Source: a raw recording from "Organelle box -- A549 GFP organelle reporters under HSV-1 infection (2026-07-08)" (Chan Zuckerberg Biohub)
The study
Live A549 human lung adenocarcinoma cells, each well carrying one GFP-tagged organelle marker, are filmed either uninfected or with mCherry-tagged herpes simplex virus 1 (HSV-1) at MOI 3. With this marker there are 18 uninfected fields (wells A1, D1) and 32 infected fields (wells B1, C1).

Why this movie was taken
It is one uninfected control field, from well D1, for comparison with infected wells. No virus was added here. Four panels show the same field: top left, GFP-SEC61B (endoplasmic reticulum marker), the archive's maximum projection, which may not span the cells' whole depth; top right, label-free phase, one plane; bottom left, the virus's mCherry channel, one plane; bottom right, Hoechst (DNA), one plane. Spinning-disk confocal, 0.351 µm per pixel. There are only 7 frames, at 0, 3, 6, 9, 12, 15 and 18 h after virus was added to the infected wells, so cells can move, divide or detach unseen between frames. Contrast is fixed, with gamma 0.7 for fluorescence; the brightest parts can saturate. Bleaching, drift and focus are uncorrected. The field was not chosen for what it shows and may be uneventful.

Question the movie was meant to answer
Without virus, what, if anything, changes over 18 h in the ER reporter, cell outlines, nuclei and mCherry channel?

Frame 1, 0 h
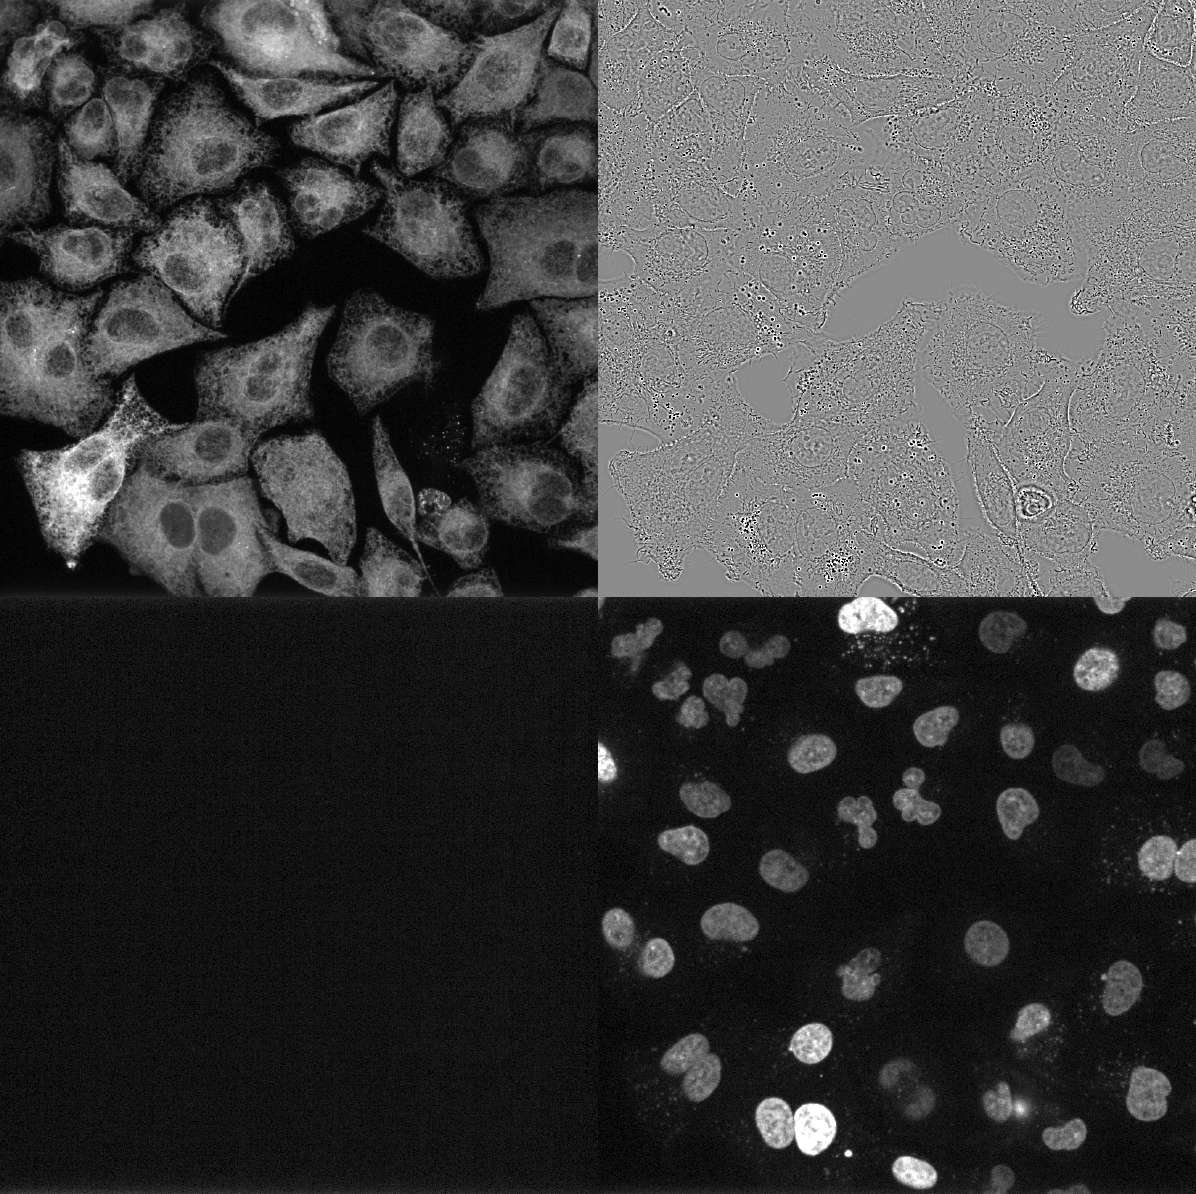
These uninfected A549 cells carry GFP on SEC61B, a small membrane-anchored subunit of the Sec61 channel through which new secretory and membrane proteins enter the ER. Because the ER is continuous with the nuclear envelope, the reporter outlines both: it is dense around nuclei, forms a fine rim around many of them, and loosens into a lacy network toward the thin cell margins. In infected wells, HSV-1 would replicate its DNA in the nucleus, make glycoproteins at the ER and bud through the nuclear envelope. This field asks how much ER, shape and nuclear change occurs without virus.

At the start the cells are mostly spread and attached in a patchy sheet, with cell-free gaps they could migrate or grow into. Reporter level varies from cell to cell, one being far brighter, probably reflecting unequal expression. Several nuclei are lobed or fragmented-looking, and some cells hold two nuclei; since their ER looks intact, past division errors are a likelier cause than death, and virus cannot be. Phase shows dark granules or droplets in some cells, and one compact, rounded body with patchy reporter beside a spindle-shaped cell, possibly a dying cell or its remains. No mitotic figure is clear, and the mCherry channel holds only background.

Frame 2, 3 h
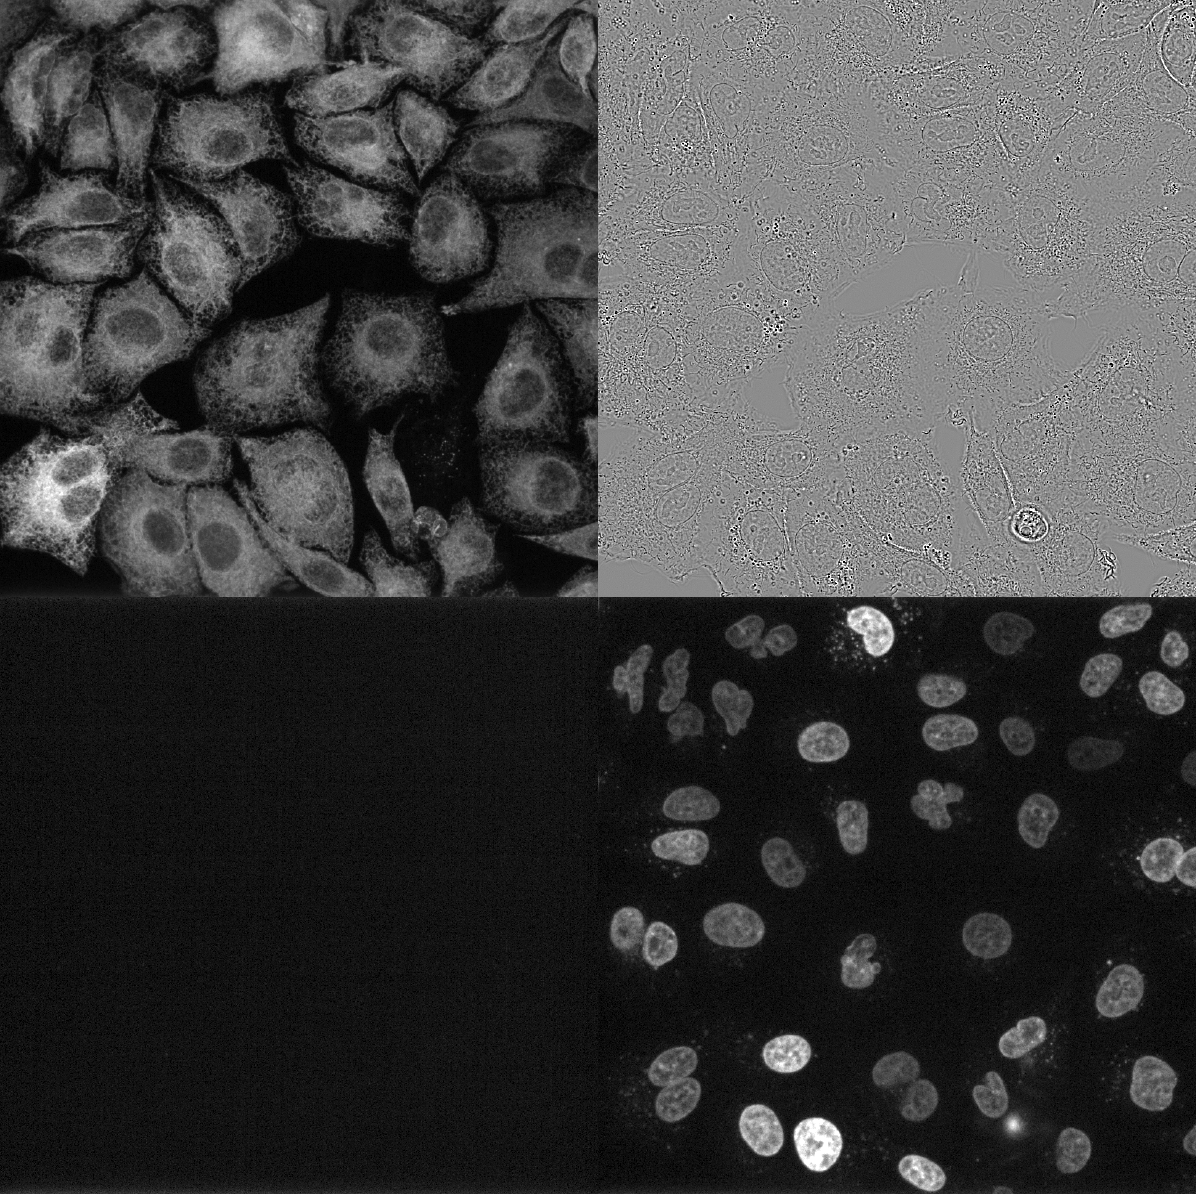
The uninfected cells keep spreading and rearranging, a baseline that needs no virus. Cells beside the central gaps advance and flatten, and phase shows the gaps shrinking. The SEC61B network reaches into these broader margins and looks lacier, probably because ER tubules extend along microtubules as the cytoplasm thins. The brightest cell shifts toward open space, trailing an ER-containing arm, and keeps both nuclei.

The pair of large, Hoechst-bright nuclei I could have counted as one binucleate cell now lie farther apart with a clear ER-free border between them, so these are two cells, perhaps sisters. One lobed nucleus seems to have become a smooth oval, although an exchange of neighbours or focus could mimic this; other nuclei remain lobed. Beside the spindle-shaped cell, the rounded body persists with blurred, compact DNA, favouring a dying cell. Its nearby "empty" area holds a nucleated cell lacking reporter ER. No division is visible, and mCherry stays at background.

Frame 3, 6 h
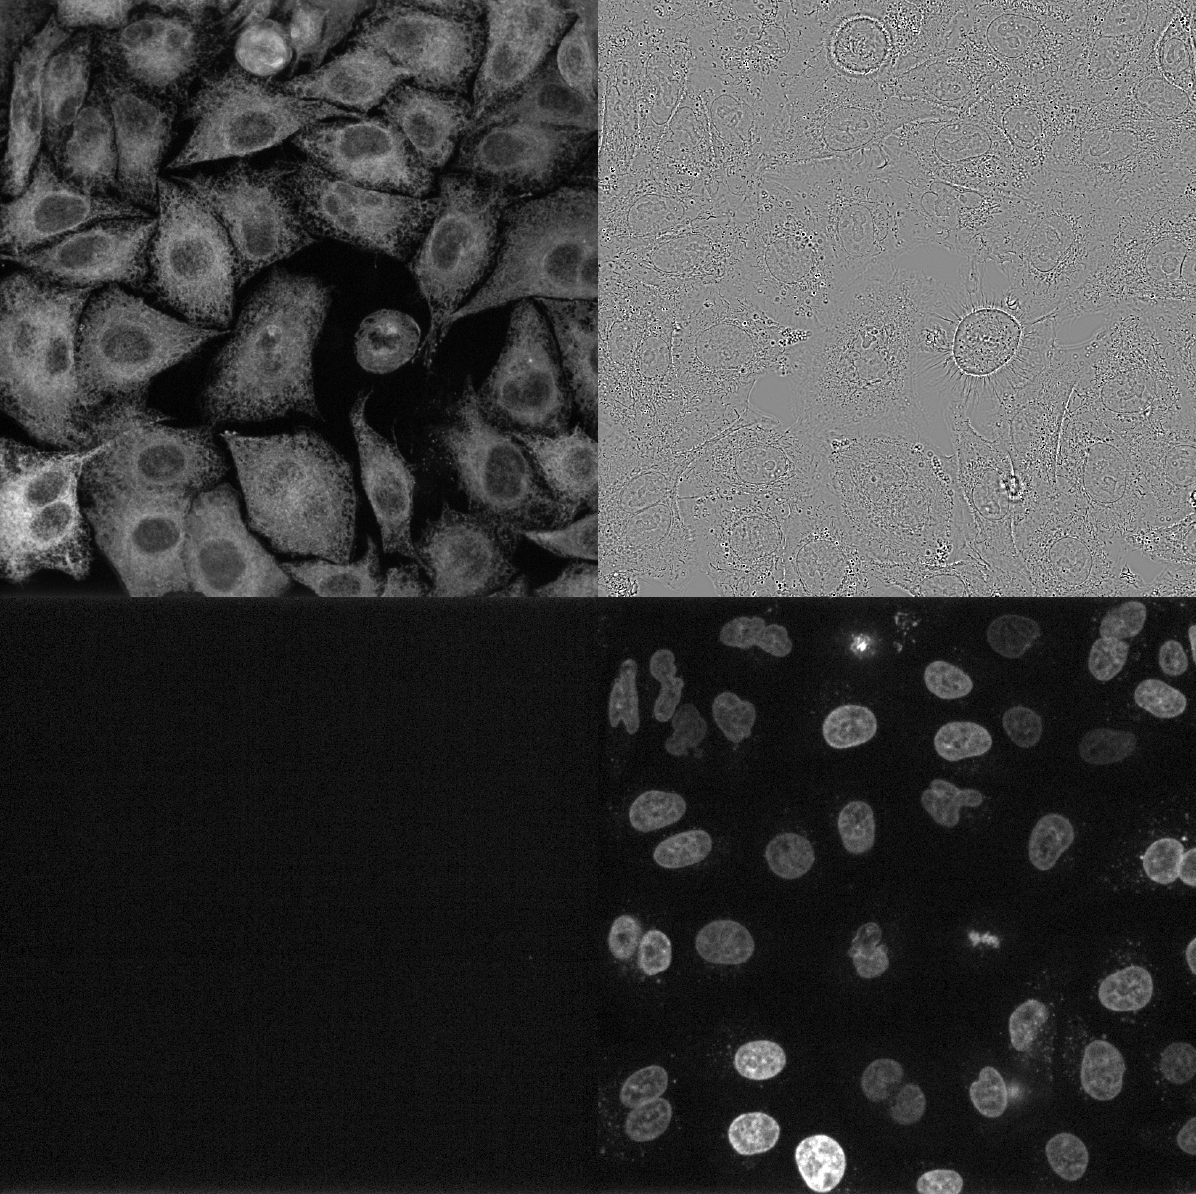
An uninfected cell has entered mitosis. The spread, single-nucleus cell at the central gap has rounded up in place, leaving radial retraction fibres that probably still anchor it to the substrate. Its chromosomes form a compact bar, so it is at or near metaphase. SEC61B no longer outlines a nucleus: the envelope has broken down, and the ER wraps the cell periphery while sparing a dark central zone around the chromosomes. Such clearing is known to keep membranes off the chromosomes during segregation. Rounding also exposes space around the cell, while its neighbours keep moving and elongating.

Near the upper edge, the cell with the bright nucleus has also rounded, with concentrated reporter and compact, blurred DNA. Mitosis or early death could explain this; no clear plate decides it. The body beside the spindle-shaped cell has shrunk to granules and lost visible reporter, supporting its reading as a dying cell or remnant. Several interphase nuclei remain lobed, and mCherry stays at background.

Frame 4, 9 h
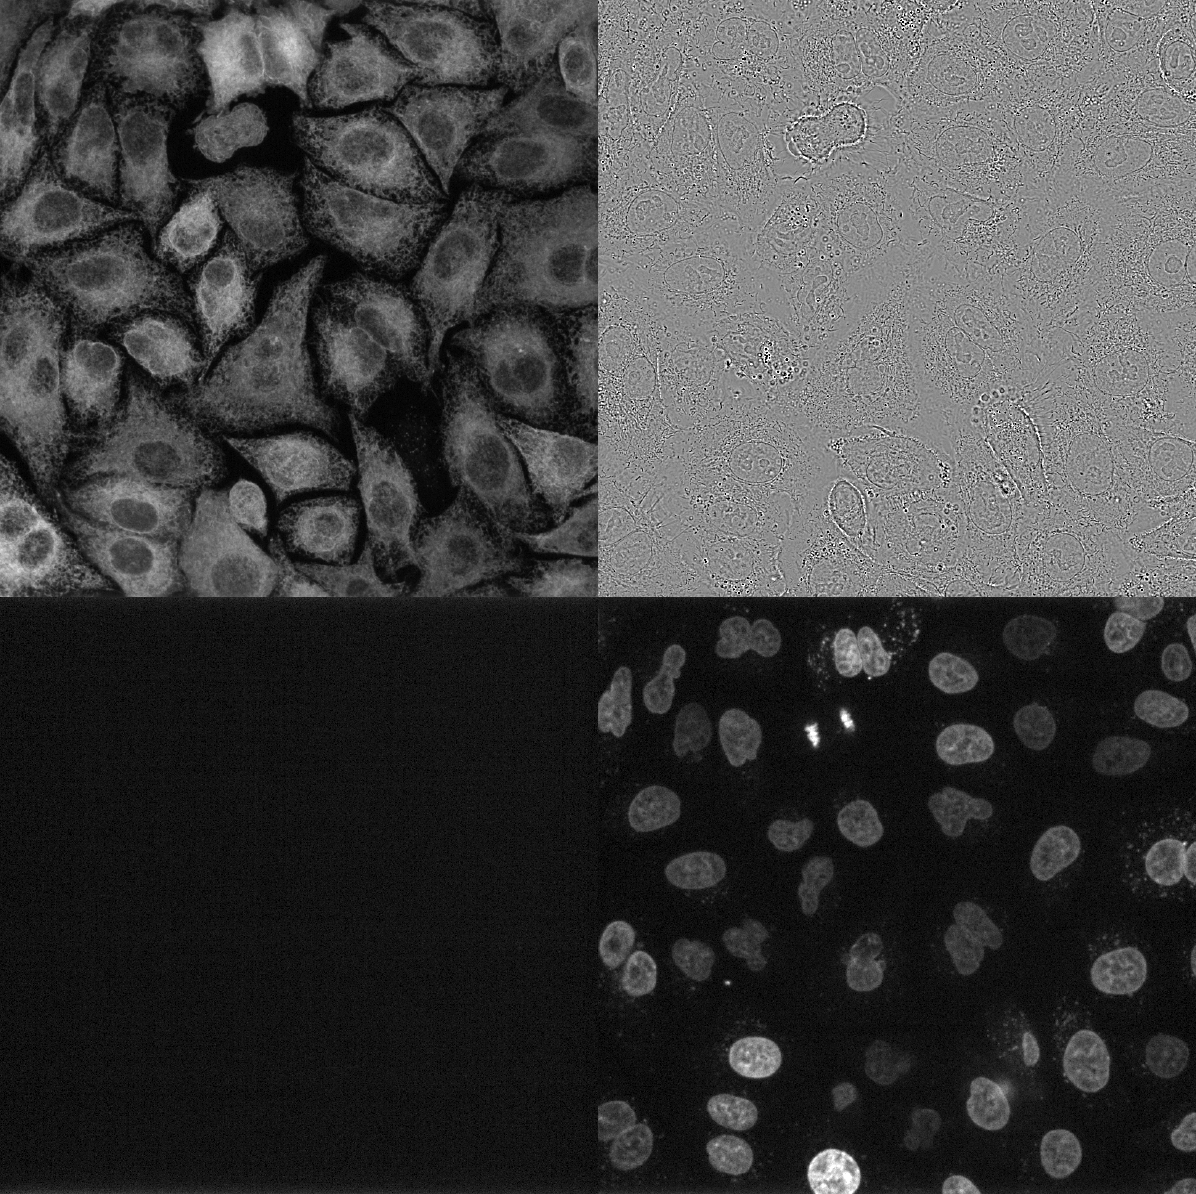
The uninfected cells divide heavily over this interval. The rounded upper-edge cell was in mitosis, not dying: it is replaced by two adjacent cells with bright nuclei and dense ER. The central metaphase cell has given way to two apposed nuclei with SEC61B rims, so the ER has rebuilt nuclear envelopes; whether cytokinesis completed is unclear. Below the upper-edge pair, a dumbbell-shaped cell in late anaphase or telophase holds two compact chromosome masses, its ER passing into both halves.

Three single cells on the left now have pairs of smaller cells in their places, best explained by unseen divisions. Their reporter looks denser, probably because the daughters have not fully spread. Below the center, three cells, one tiny, replace a cell with two nuclei or lobes; a multipolar division is likely but unseen. Several daughters have lobed nuclei, so lobes can form around mitotic exit, through segregation errors or uneven envelope rebuilding. Some lobes relax: without visible division, a nucleus that was trilobed at 0 h in the upper-left group has smoothed and grown from about 190 to 235 µm² in section.

The reporter-negative cell's nucleus has narrowed and its margin bears blebs, suggesting contraction or early death. mCherry remains at background.

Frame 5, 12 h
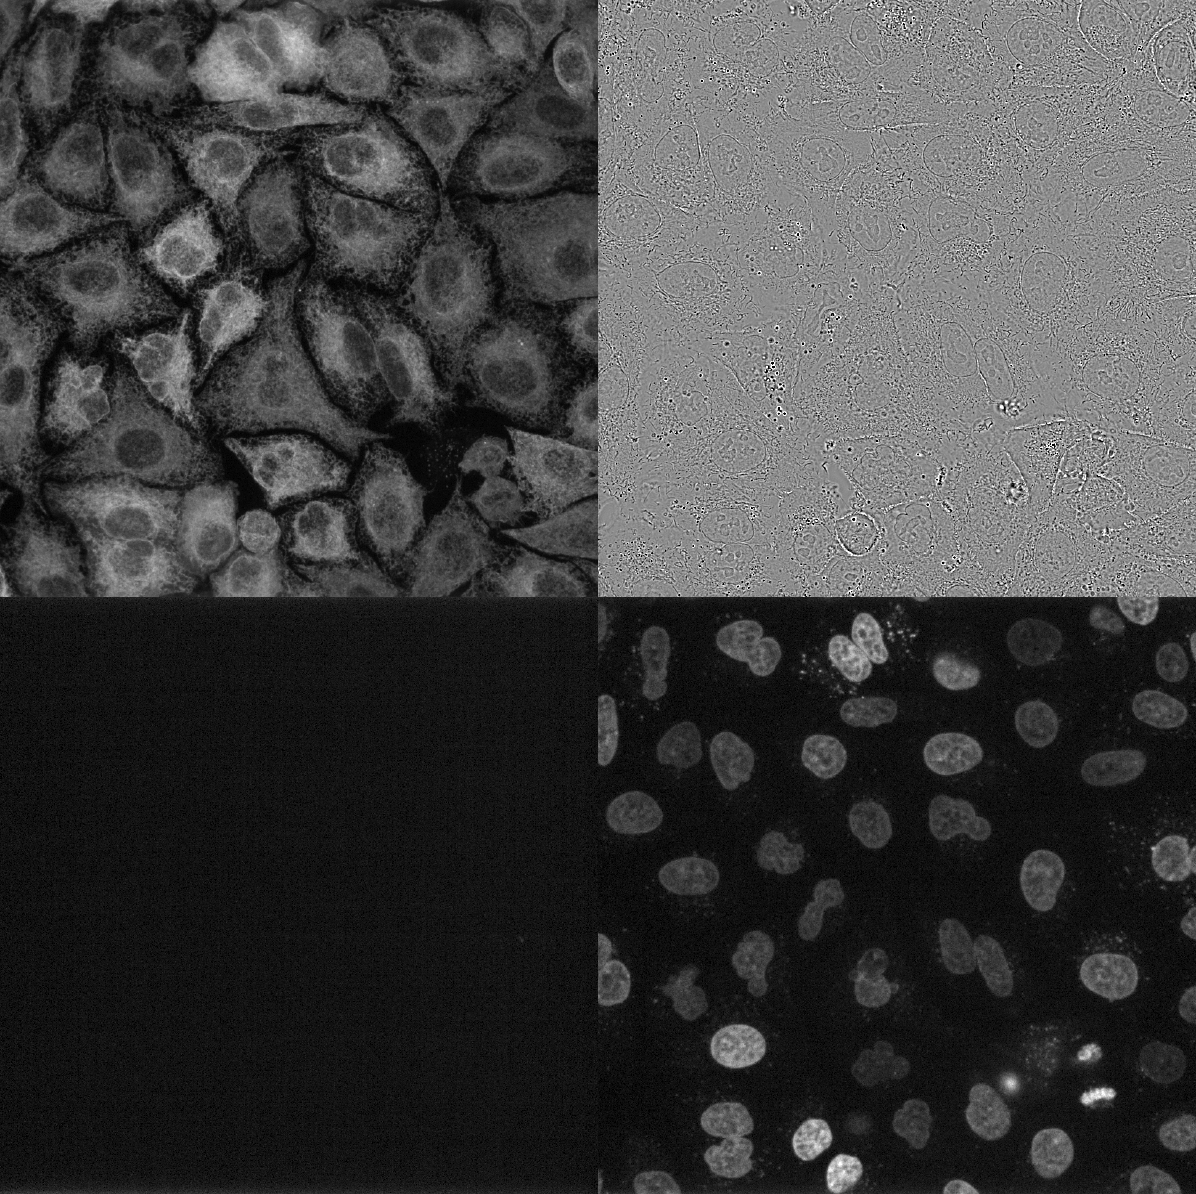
The uninfected cells complete one round of divisions and begin another. The dumbbell-shaped mitotic cell has left two spread daughters: SEC61B rims single nuclei and reaches into lacy margins that fill the space freed by rounding, so envelope rebuilding and re-spreading fit within 3 h. The bright nucleus at the lower edge is now two, best explained by an unseen division. To the right of the dark, reporter-poor area, a cell has two rounded halves with compact chromosome masses, in late anaphase or telophase.

The central apposed nuclei have separated, with ER mostly on their outer flanks, favouring completed cytokinesis. Daughters on the left and below center flatten with spiky margins, and SEC61B outlines their multilobed nuclei more clearly; flattening may reveal lobes formed at mitotic exit. The tiny cell has rounded and its DNA is faint and blurred, perhaps lying outside the focal plane; its health is unclear.

The reporter-negative cell is still outlined by phase in the dark area, with granular cytoplasm, but its DNA is now diffuse and speckled without a sharp nucleus. Loss of focus, mitotic entry or damage could each explain this. The blurred DNA body nearby need not come from it: it lies on the granular remnant that has stayed beside the spindle-shaped cell since the start. mCherry remains at background.

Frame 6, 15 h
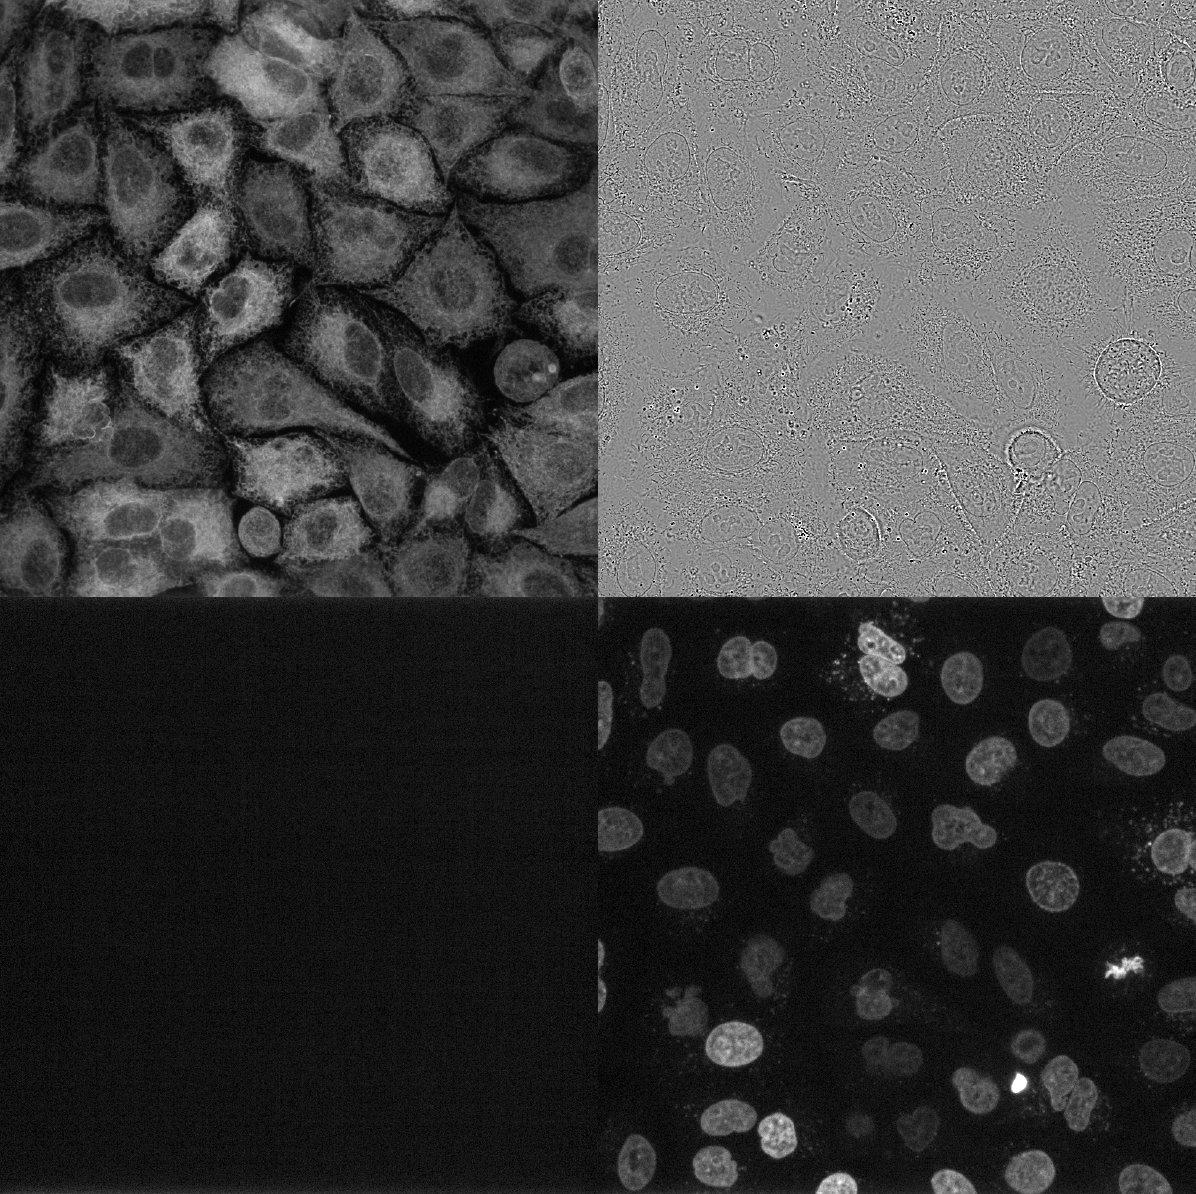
The uninfected cells keep cycling: the cell with the large, bright nucleus above the 12 h telophase pair has rounded up. Its chromosomes form a compact but ragged mass and SEC61B shows no nuclear rim, so its envelope has broken down, probably in prometaphase; two very bright compact SEC61B spots beside the chromosomes may be stacked ER. To its left, a nucleus has become rounder, with speckled DNA; prophase is possible.

The telophase cell has left two adjoining nuclei with SEC61B rims and ER massed on their outer flanks, as in the earlier central pair, whose nuclei have now moved farther apart. Daughters on the left spread and regain lacy ER, but their nuclei are still lobed after about 6 h. Relaxation can be slow: nuclei that were deeply lobed at 0 h above the central gap and in the upper-left group are now larger and smoother without visible division. The broad central cell has withdrawn its upper arm and tapered, showing continued motility.

Where the reporter-negative cell lay, a rounded, reporter-poor cell holds ring-like DNA, and phase shows a circular body inside it. It is probably the same cell, rounding for mitosis or from stress. The intensely condensed DNA clump beside it sits on the old granular remnant, now sharply focused, so it is no evidence of a new death. The tiny round cell persists. mCherry stays at background.

